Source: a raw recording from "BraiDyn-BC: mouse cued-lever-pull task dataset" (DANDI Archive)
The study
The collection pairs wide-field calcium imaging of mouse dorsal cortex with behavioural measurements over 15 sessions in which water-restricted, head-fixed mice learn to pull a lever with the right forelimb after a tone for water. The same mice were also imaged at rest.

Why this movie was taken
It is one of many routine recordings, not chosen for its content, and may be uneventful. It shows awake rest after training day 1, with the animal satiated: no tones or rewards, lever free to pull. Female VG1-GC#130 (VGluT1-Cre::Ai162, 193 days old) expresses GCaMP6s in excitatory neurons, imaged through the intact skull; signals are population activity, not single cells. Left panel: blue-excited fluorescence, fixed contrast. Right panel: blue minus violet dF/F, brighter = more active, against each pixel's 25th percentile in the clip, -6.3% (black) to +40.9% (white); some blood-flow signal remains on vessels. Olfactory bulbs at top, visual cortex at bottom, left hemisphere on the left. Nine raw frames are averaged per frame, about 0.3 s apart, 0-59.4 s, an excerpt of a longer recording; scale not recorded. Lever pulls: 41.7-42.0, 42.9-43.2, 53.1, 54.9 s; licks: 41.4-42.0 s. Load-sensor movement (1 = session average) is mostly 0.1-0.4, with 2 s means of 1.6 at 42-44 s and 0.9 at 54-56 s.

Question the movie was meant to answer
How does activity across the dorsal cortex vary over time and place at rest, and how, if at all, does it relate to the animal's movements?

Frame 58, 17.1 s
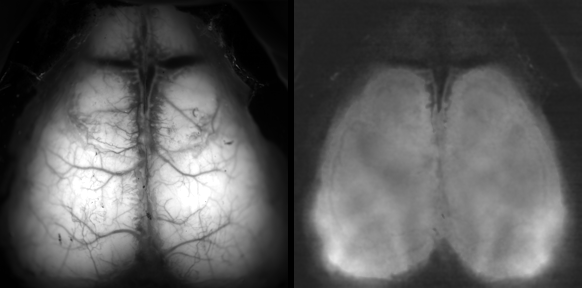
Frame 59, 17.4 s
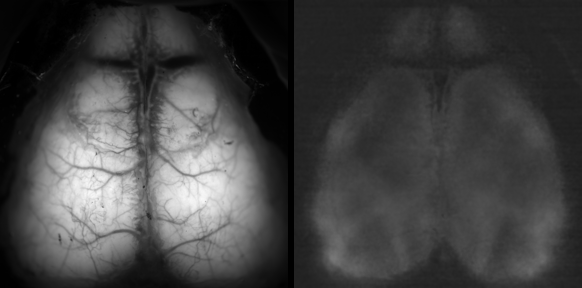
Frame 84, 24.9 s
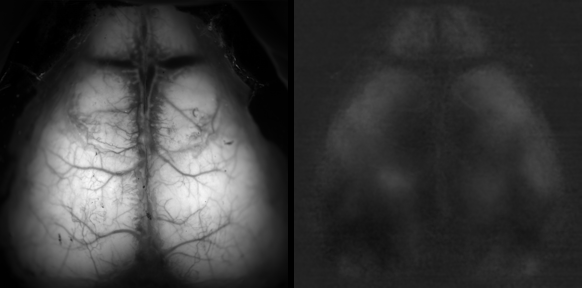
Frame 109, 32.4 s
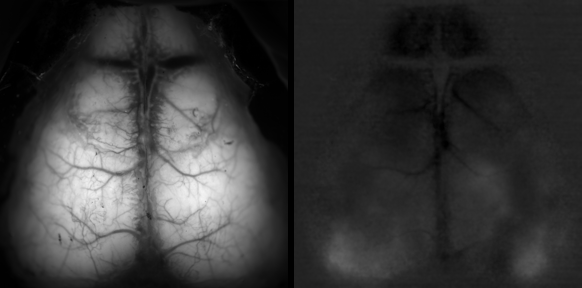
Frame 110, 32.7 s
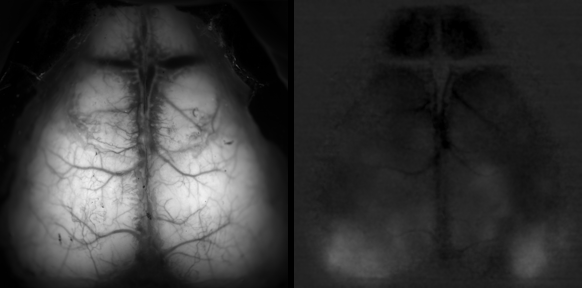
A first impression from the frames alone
Cortex-wide activations that fill the cortex but leave the olfactory bulbs out. Seen: nearly all visible cortex, including medial somatosensory-parietal areas and visual cortex, rises within one or two frames and mostly collapses within 0.3-0.6 s, with posterolateral margins among the strongest. The bulbs stay near baseline at 17.1 s and near the floor at 33.0 s, so an illumination change is unlikely. Inference: a shared thalamic or neuromodulatory volley, or a response to an unrecorded sound given the posterolateral (possibly auditory-temporal) emphasis. This posterior recruitment fits the described anterolateral interictal-like events poorly, so it may be a second event class.

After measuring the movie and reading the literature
Brief whole-cortex flashes at rest, two different patterns
In a resting mouse, nearly the whole surface of the cortex twice brightened for about half a second while the smell-processing bulbs barely changed; the two flashes had different spatial patterns, and similar brief flashes appeared in two of four mice, but whether they are abnormal spike-like activity or normal arousal or movement activity is untested.

What could not be tested comes first: there is no LFP, full-rate trace, video or sound record here, so the cause of these flashes is inferred.

What is seen is firm. Twice in this minute of rest nearly all visible cortex of mouse #130 lit up and went dark within about half a second. Mean corrected fluorescence rose from 0 to 18% at 16.8-17.1 s and from 0 to 14.6% at 33.0 s; 100% and 91% of cortical pixels rose by more than 5%. In undamped blue light the olfactory bulbs rose only 2-3% against 15-17% in cortex. The estimated violet signal stayed flat, there are no repeated frames, and the image moved at most 0.2 px. Averaging nine frames can hide how brief the events are and in what order areas light, but cannot create them.

The two flashes are not alike. At 17.1 s the brightest tenth of cortex is wholly posterior; at 33.0 s none of it is. The later flash matches this clip's anterolateral flashes (r 0.70-0.78) and is anticorrelated with the earlier one (r -0.35). The reader's single posterolateral class is therefore not supported.

Comparable brief transients number 23 across four of six movies and two of four mice, with none in the other two mice. The positive mice are 193 days or older and the negatives about 115 days, so age, batch and animal are confounded. Sixteen are anterior-weighted. Size, brevity, rate and location fit the interictal-like events known from several GCaMP6 lines, which I rate at about 50%. Evidence against this is real: the authors say their animals lack such activity; in #127 five of nine transients, and in one #130 session two of two, fall near lever-pull onset (p=0.033 and 0.012), though none of eight do in this clip; and a post-event dip is not above chance in any session. A brief arousal or small movement (35%) is the main rival. An unrecorded sound (5%) is unlikely: five of six tone responses in this mouse look different.

A second, posterior class is possible but not shown. All six posterior-weighted transients come from mouse #130, two in each of three sessions, and those in its task sessions resemble each other. The 17.1 s flash, however, resembles them no better than many ordinary frames do.

What is left as new is small: possible occurrence in this genotype in two of four mice sampled for one minute per movie, and a reason to recheck those two animals at full rate alongside the video and load sensor.

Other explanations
1. Physiological global transient (thalamic or neuromodulatory volley, micro-arousal, preparation or consequence of a small movement); about 35%. For: load means are coarse and video is unavailable; 7 of 11 transients in #127 and one #130 session lie near a lever-pull onset; other6 f14 coincides with a tone, a pull and licking. Against: in main 0 of 8 do; movement-linked activity at 41.4-43 s in the same clip is sustained for seconds with a different map; two other mice that also moved show no brief transients at this threshold.
2. Response to an unrecorded sound; about 5%. For: f58 is bright on the posterior lateral rim. Against: sound-attenuated box; six task tones in the same mouse gave cortex changes from about -8 to +14%, and maps unlike f58 in 5 of 6. One tone, during a falling signal, gave r=0.41 with f58. A 10 kHz tone does not stand in for every sound.
3. Illumination, motion, projection or averaging artefact; <3%. Violet estimate flat, no duplicates, shift at most 0.2 px, uneven spatial pattern. Averaging nine frames can only lower and widen a brief event and hide its onset order. Surface signals may include scattered or deep light, so the smooth all-cortex fill could be partly optical spread.
4. f58 as a member of a distinct posterior class; about 15%, overlapping with the explanations above. For: 6 of 6 posterior-weighted transients come from mouse #130, and those of its two task sessions resemble one another (r 0.64-0.92). Against: f58 matches them only at 0.16-0.47, below the 90th percentile (0.49, 0.55) of ordinary frames. One mouse.

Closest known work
Nearest opened: PMC5604087 (Steinmetz 2017), interictal-like flashes in GCaMP6 lines. Same: >10% dF/F, brevity, rate, bilateral form, mostly anterolateral location, occasional visual or retrosplenial events. Differs: VGluT1-Cre;Ai162 is not among its tabulated genotypes (Slc17a7;Camk2a-tTA;Ai93 1/5, Slc17a7;Ai95 0/7); it has LFP support, this movie has none. Left as new: only a possible occurrence in this genotype (2 of 4 mice) and posterior-weighted examples in one mouse.
PMC6086366 (Daigle 2018, describes Ai162; cited by the source paper): attempted, not in the open collection, so its Ai162 incidence is unchecked.
PMC5550430 (not opened, abstract only): drug-induced interictal events starting in V1 of awake mice; focal and pharmacological.
PMC10592480 (not opened, abstract only): pan-cortical activity related to behavioural state; a lead for the physiological rival.
PMC9905016 (not opened, abstract only): sound-evoked V1 activity explained by small body movements; a lead.
PMC13738511 (opened, 2,031 characters available): no match for the dataset name or aberrant events.

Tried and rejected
Illumination, motion, duplicate frames: rejected. Damping of the bulbs by display: rejected from undamped blue. Sound-evoked pattern: 5 of 6 tone maps do not match, single trials only. Late bulb recruitment: p=0.21 over five events. Grouping f57-59 with f111-112 as one class: rejected (r -0.23 in a check, -0.35). f58 as the same pattern as posterior events of later sessions: not specific. Post-event suppression as a spike-like feature: offered in the first draft, dropped because no session exceeds chance (p=0.50, 0.72, 0.77, 0.81). Lever coupling: 0/8 main, 1/4, 2/2 (p=0.012), 5/9 #127 (p=0.033), with a looser criterion 1/9, 1/4, 2/3 and 6/11. Could not be run: LFP, full-rate width and onset order, violet channel directly, video, microphone, other rest sessions.

